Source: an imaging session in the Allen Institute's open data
# A fast sheet above a slow one, and pictures that keep changing their cells

In the primary visual cortex of this mouse, the quickest and the slowest sheets of neurons lie 37 µm apart. Cells 196 µm deep tend to answer a picture first. Cells just beneath them are, on average, pushed down at that moment, and answer almost 50 ms later. Through all depths, an unchanging picture is handed abruptly from one group of cells to another, perhaps because the eye has moved. The circuit also registers how long ago it last saw each picture, over minutes. And it responds clearly to one picture that the mouse almost never reports.

## The circuit and the task

The textbook route through visual cortex runs from the thalamus to layer 4, up to layers 2 and 3, and down to the output cells of layer 5, with inhibitory neurons shaping each step. This session samples 3,156 neurons in a column 400 µm wide, in eight planes from 59 to 311 µm deep, each imaged about 11 times a second. The calcium indicator, jGCaMP8s, is concentrated in cell bodies and expressed under a driver common to neurons in general. Most of the cells are presumably excitatory, but inhibitory ones are mixed in and cannot be told apart.

The mouse, a seven-month-old female, was at a late stage of training on change detection. One of eight natural pictures flashed for 250 ms every 750 ms, with grey between. Licking when the picture changed earned water, and licking early postponed the change. The hour held 206 changes and 167 omitted flashes, and was followed by five minutes of grey and a repeated film. The mouse was running on 91% of flashes and averaged 20 cm/s, so this is cortex in an active animal.

Responses below are percentage changes in fluorescence, usually 80 to 330 ms after picture onset relative to just before. Pictures are named by their catalogue numbers.

The standard results hold. At least one picture excited 68% of cells and at least one suppressed 22%, by more than five percentage points, whereas fewer than 0.1% passed the same test with scrambled flash times. Most excited cells (64%) answered only one or two pictures. The population identified the picture on 99% of held-out flashes from its activity 50 to 180 ms after onset.

## The fastest sheet sits directly above the slowest

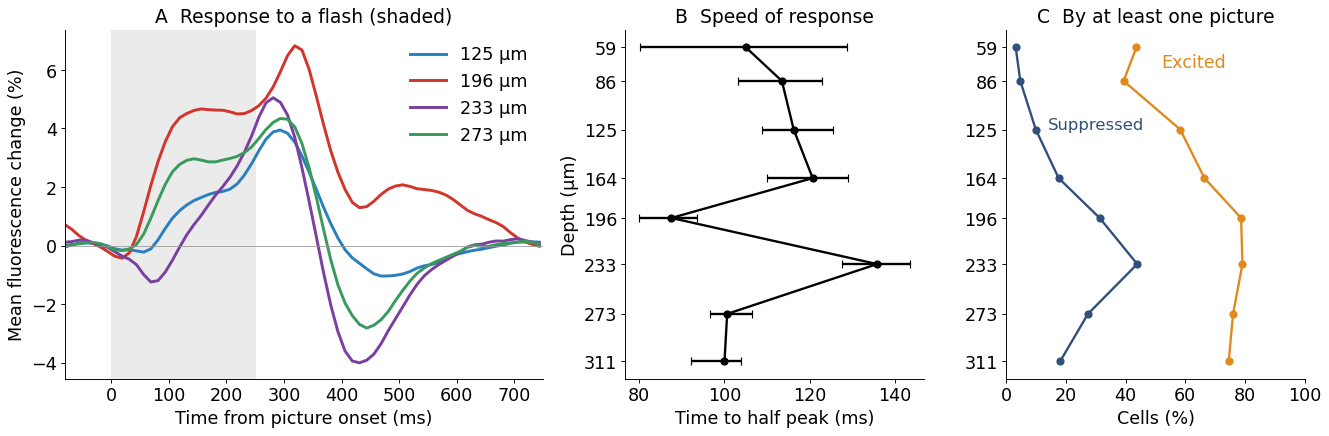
Cells at 196 µm reached half their peak response a median of 88 ms after picture onset. Cells at 233 µm took 136 ms. The two deepest planes were quick again, at about 100 ms, and cells from 86 to 164 µm took 114 to 121 ms. Single cells overlapped: the middle half of well-driven cells spanned about 70 to 130 ms at 196 µm and 110 to 170 ms at 233 µm. These are calcium timings, counted from a faint trace of screen light that led the logged onset by 40 to 50 ms, so the differences are more trustworthy than the absolute values.

The slow sheet was also the most suppressed. Pictures suppressed 44% of its cells, compared with 31% at 196 µm and 3 to 10% in the top three planes. Its suppressed cells fell by 10 points after a flash and by only 1 when the flash was omitted. At 196 µm, about 40% of the fall happened even without a flash, as activity left by the previous one faded.

The slow sheet's mean activity dipped while the sheet above was rising, climbed through the rest of the flash, and dropped to a trough about 170 ms after the picture vanished (panel A). A quarter of its cells fell more than five points below their pre-flash level in that second dip. It was also the most active sheet on a plain grey screen, which gives it more to lose and makes its suppression easier to see.

The delay between the two sheets appeared for all eight pictures, in all four quarters of the field, and among cells with similar response sizes. Scan order does not explain it, because the fast plane was imaged at the same instant as the much slower plane at 164 µm. Nor does subtraction of background light: 99% of suppressed responses were also decreases in raw fluorescence, while the surrounding tissue typically brightened slightly.

The profile resembles a compressed cortical column. The fast cells at 196 µm would be layer 4, although they are no smaller than cells in the planes on either side. The slow, suppressed sheet would be the top of layer 5. The quick cells below it, which are larger (about 12.5 µm across, against 10.8), would be deeper layer 5. In mouse touch cortex, layer 4 suppresses layer 5 through fast inhibitory neurons (Pluta and colleagues, 2015), and such a circuit could produce the dips seen here.

That assignment is a guess, and the recorded depths argue against it. Other imaging work places layer 4 near 350 µm and counts 150 to 250 µm as layer 2/3 (O'Herron and colleagues, 2020). Either this cortex is unusually thin, or the depths are underestimates, or layer 2/3 contains a remarkably sharp functional boundary. Histology could decide.

Responsiveness rose with depth, as it did in that study. Pictures excited about 40% of cells in the top two planes and 75 to 79% from 196 µm down. The film reliably drove 14% of the shallowest cells and 85% of the deepest.

## One picture, several groups of cells

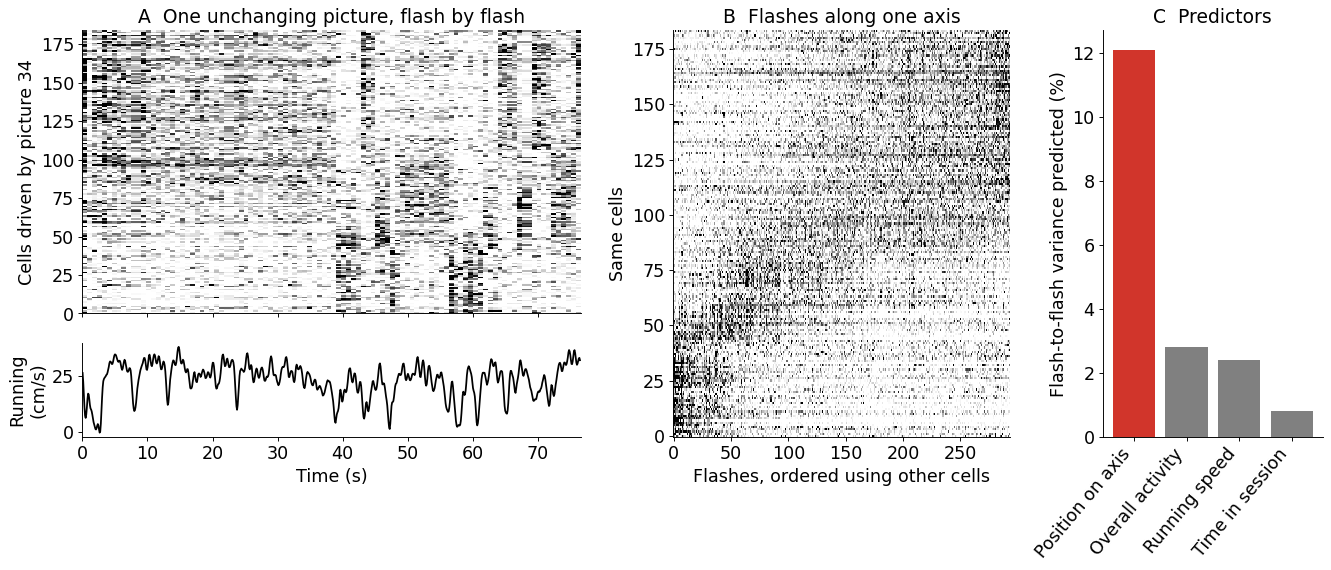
A repeated picture did not keep the same cells. In the especially clear example in panel A, where dark marks are responses, one group answers picture 34 steadily for almost 40 seconds. Then, between one flash and the next, it falls quiet and another group takes over. Further handovers follow, although the picture never changes.

The patterns evoked by each picture could be ordered along one main axis, with different cells favouring different stretches of it (panel B). This axis held about half of the variation that the driven cells shared, and the whole column moved along it together. Two separate sets of planes agreed on its position with correlations of 0.91 to 0.98 for seven pictures, and 0.72 for the eighth. Movement was jerky: 74% of steps between flashes were smaller than half a standard deviation of position, while 11% were jumps of more than one and a half.

The effect on single cells was large. Of 2,617 strong pairings of a cell with a picture, 51% differed more than twofold between the two sides of the axis. Cells clearly favouring the same side fluctuated together (mean correlation 0.19), and cells clearly favouring opposite sides fluctuated in opposition (−0.16). Across all pairs of cells the average was only 0.01, which conceals this structure entirely. The population patterns on the two sides correlated at a median of just 0.33. By comparison, average patterns from the first and last thirds of the hour correlated at 0.79.

Running is related to the shifts but does not account for them. Position on the axis correlated with speed at about 0.5, and jumps tended to accompany braking or acceleration. Yet position, read from other cells, predicted on average 12% of a strongly driven cell's flash-to-flash variance on held-out flashes. Speed predicted 2.4%, overall activity 2.8% and time in the session 0.8%.

A change in a cell's excitability, or its slipping out of focus, should affect its responses to all pictures in the same direction. Instead, of 279 cells affected for two or more pictures, 144 gained for one picture and lost for another. Position also carried over when the picture changed (correlation 0.65 between the flashes on either side, or 0.4 after allowing for running and time in the session), so it seems to belong to the animal and not to one group of cells.

The likeliest cause is gaze. Head-fixed mice make rapid, mostly horizontal eye movements of about 12 degrees when they try to turn their heads (Meyer and colleagues, 2020). Each would place a different part of the picture on a cell's receptive field, giving abrupt, shared, picture-specific changes along one dimension. No eye recording was available, so this remains an inference. If it is right, much of what looks like shared internal noise here is an accurate report of a displaced image.

Jumps partly mimicked a real change. They raised the mean response by 1.2 to 1.5 percentage points, against about 3 for a new picture, as expected if unadapted cells are recruited. The mouse licked wrongly after 29% of jumps (22 of 76) and 18% of steady flashes. That evidence is modest (p = 0.03), and preparing to lick might itself move the eye. Picture identity largely survived the shifts: a readout built on one side of the axis was 86 to 88% correct on the other.

## Superficial cells adapt most

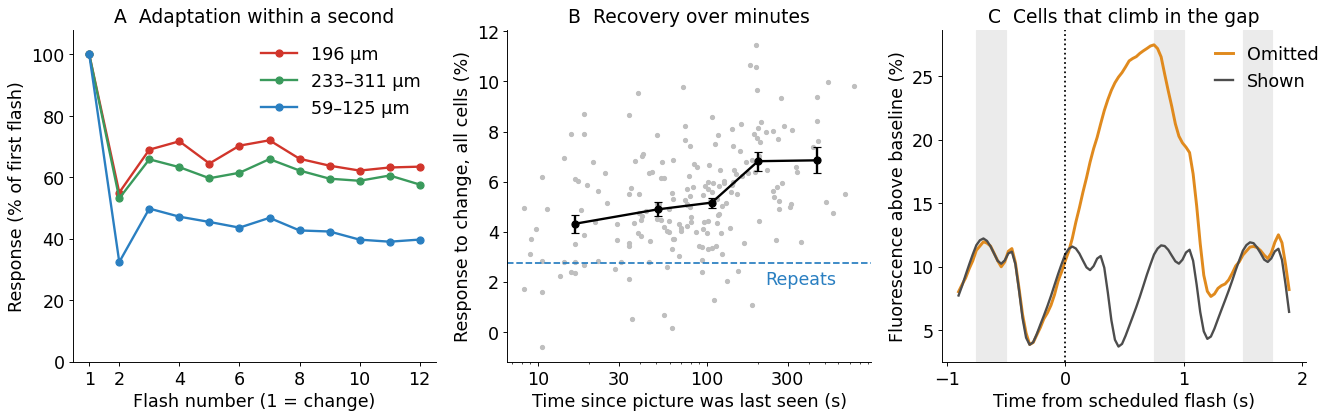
Cells lost much of their response after a single flash of a new picture (panel A). By the sixth to twelfth flash, well-driven cells at 196 µm kept 66% of their first response. Deeper cells kept 61%, and cells at 59 to 125 µm only 42%. Of 1,279 well-driven cells, 48% declined significantly with repetition and 1% grew.

Licking and reward are not the cause, since the decline was similar after changes the mouse missed (to 68% at 196 µm and 44% superficially). The extra dip on the second flash was different. It appeared mainly after rewarded changes, when the mouse was braking and drinking.

Averaged over all cells, a new picture evoked 1.4 times the response to a repeat in the fast sheet, and three times in the top three planes. The superficial cells thus emphasise change, although they still identified a repeated picture on 99% of flashes. Synapses that weaken with use could do this, with each relay adding its own loss. Models built on such synapses reproduce both neural adaptation and the errors of mice in this task (Hu and colleagues, 2021). This session cannot separate that mechanism from a build-up of inhibition.

## A picture leaves a trace for minutes

The task requires a memory of half a second, but these cells carried a much longer one (panel B). A picture returning within 30 seconds of its last appearance evoked a mean response of 4.3% across all cells. After more than 150 seconds away it evoked 6.8%. Repeats evoked 2.7%. Other pictures filled the interval, and how long they had been away made no difference, so the trace is tied to the particular picture and survives interference.

Each doubling of the absence added about 0.55 percentage points on average, after allowing for which picture it was, running speed, licking, time in the session and the length of the preceding run. The effect persisted among absences longer than a minute and levelled off at about three. None of 5,000 shuffles within ten-minute stretches matched it. It was present at every depth range examined and was no longer clear by the fourth and fifth flashes.

This trace explains a small part of an apparent fatigue over the hour. Responses to changes fell from about 7% in the first third to 5% in the last, while responses to repeats stayed at 2.5 to 2.6%. As the mouse made fewer early licks, changes came faster, and the median absence shrank from 140 to 68 seconds. That accounts for about a quarter of the fall. The rest could reflect a still slower habituation or waning motivation.

A slowly recovering component of synaptic depression is one plausible mechanism for the trace. Another is a burst of arousal on seeing something long absent. Cells not classed as driven by the picture showed the effect too, at under a third of the size, which leaves room for both.

## Cells that climb when a flash is missing

When a flash was omitted, 358 cells (11%) increased their activity, compared with about 30 passing the same test after ordinary flashes. They made up 17% of cells at 233 and 273 µm, a similar share of the few cells at 59 µm, and 8 to 9% from 86 to 196 µm. On held-out omissions such cells rose by 18 percentage points, and they rose whether the mouse sped up or slowed down.

Their timing argues against a signal of surprise (panel C). They begin to climb about 250 ms before every scheduled flash. A flash interrupts the climb, and an omission lets it continue. The same cells stayed active through the five minutes of grey after the task, at 16% above baseline against 7% late in the task at the same running speed, and were nearly quiet during the film. Other cells showed no such increase on grey.

These look like cells that prefer a blank screen and are released from visually driven inhibition. They did overshoot their steady grey level during omissions, reaching about 25%, so rebound or expectation may add something. VIP inhibitory neurons are known to ramp in this way when the pictures in this task are familiar (Garrett and colleagues, 2020), but 11% of all neurons is too many for that class alone.

The mouse waited out the gap and reacted to its end. While engaged and not already licking, it licked during 1 of 32 omissions, but after 23 of 37 flashes that followed one, against 18% of ordinary repeats. The gap also restored part of the adapted response. Well-driven cells at 196 µm answered the old picture with about 85% of their response to a new one, up from 66%. Superficial cells reached about 60%, up from 42%. To the cortex, a picture after a gap looks partly new, which may be why the mouse licks.

## A picture the cortex sees and the mouse ignores

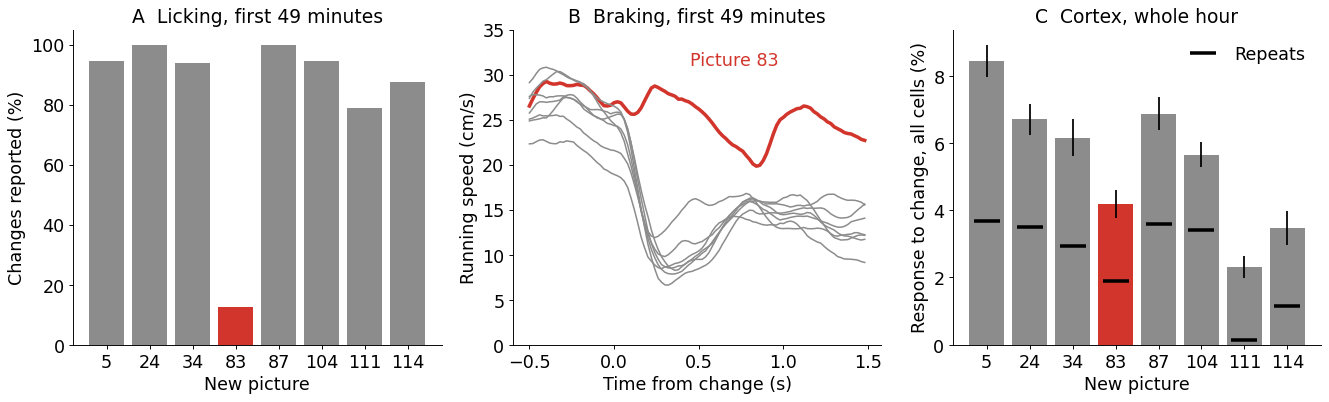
For the first 49 minutes the mouse reported 111 of 120 changes to seven of the pictures, typically licking after about 0.4 seconds. It reported only 2 of 16 changes to picture 83. It did not even brake at the usual moment, although other changes cut its speed by 9 to 20 cm/s. It readily reported changes away from that picture (16 of 17), and licked wrongly at only 7% of its repeats, against 18% overall.

The cortex had the information. Picture 83 excited 17% of cells, and the population identified it correctly on all 25 scored changes in the hour. Its first flash evoked about twice the response of its repeats, and could be told from them as well as for any other picture. Its mean response of 4.2% was on the weak side. But pictures 111 and 114 evoked less, 2.3% and 3.5%, and the engaged mouse reported them 79% and 88% of the time. A simple threshold on this column's total activity cannot explain the choices.

Nor does response speed single it out. Cells preferring picture 83 were slow, reaching half peak at 146 ms against 107 ms for the rest, but the most strongly driven of them were about as quick as those for other pictures. Cells preferring picture 104 were similarly slow, at 134 ms, and that picture was reported 94% of the time.

Familiarity is one guess. As I recall the Institute's picture sets, 83 and 111 also belong to a companion training set, and a mouse that licks for less familiar pictures would neglect them. They were indeed the two least reported. I could not confirm this mouse's history, and its good performance on 111 fits poorly.

In the last 11 minutes the mouse reported only 24 of 65 changes, and now the weakest pictures suffered too. It reported 2 of 17 changes to pictures 111 and 114, against 21 of 38 to the five that drove the column hardest. Picture for picture, though, and leaving 83 aside, the cells answered reported and missed changes alike in that period (4.4% and 4.7%). A less motivated mouse may demand a stronger signal. Whether it licks on a given change is probably settled in other circuits, or by parts of the visual field that this column does not cover.

## How far this goes

All of this comes from one column in one mouse on one day. The timing difference between neighbouring sheets, the collective jumps, the depth gradient of adaptation and the minutes-long recovery are measurements that survived the available controls. The layer names, the eye movements and the synaptic mechanisms are interpretations, which would need histology, eye tracking and identified cell types to test.

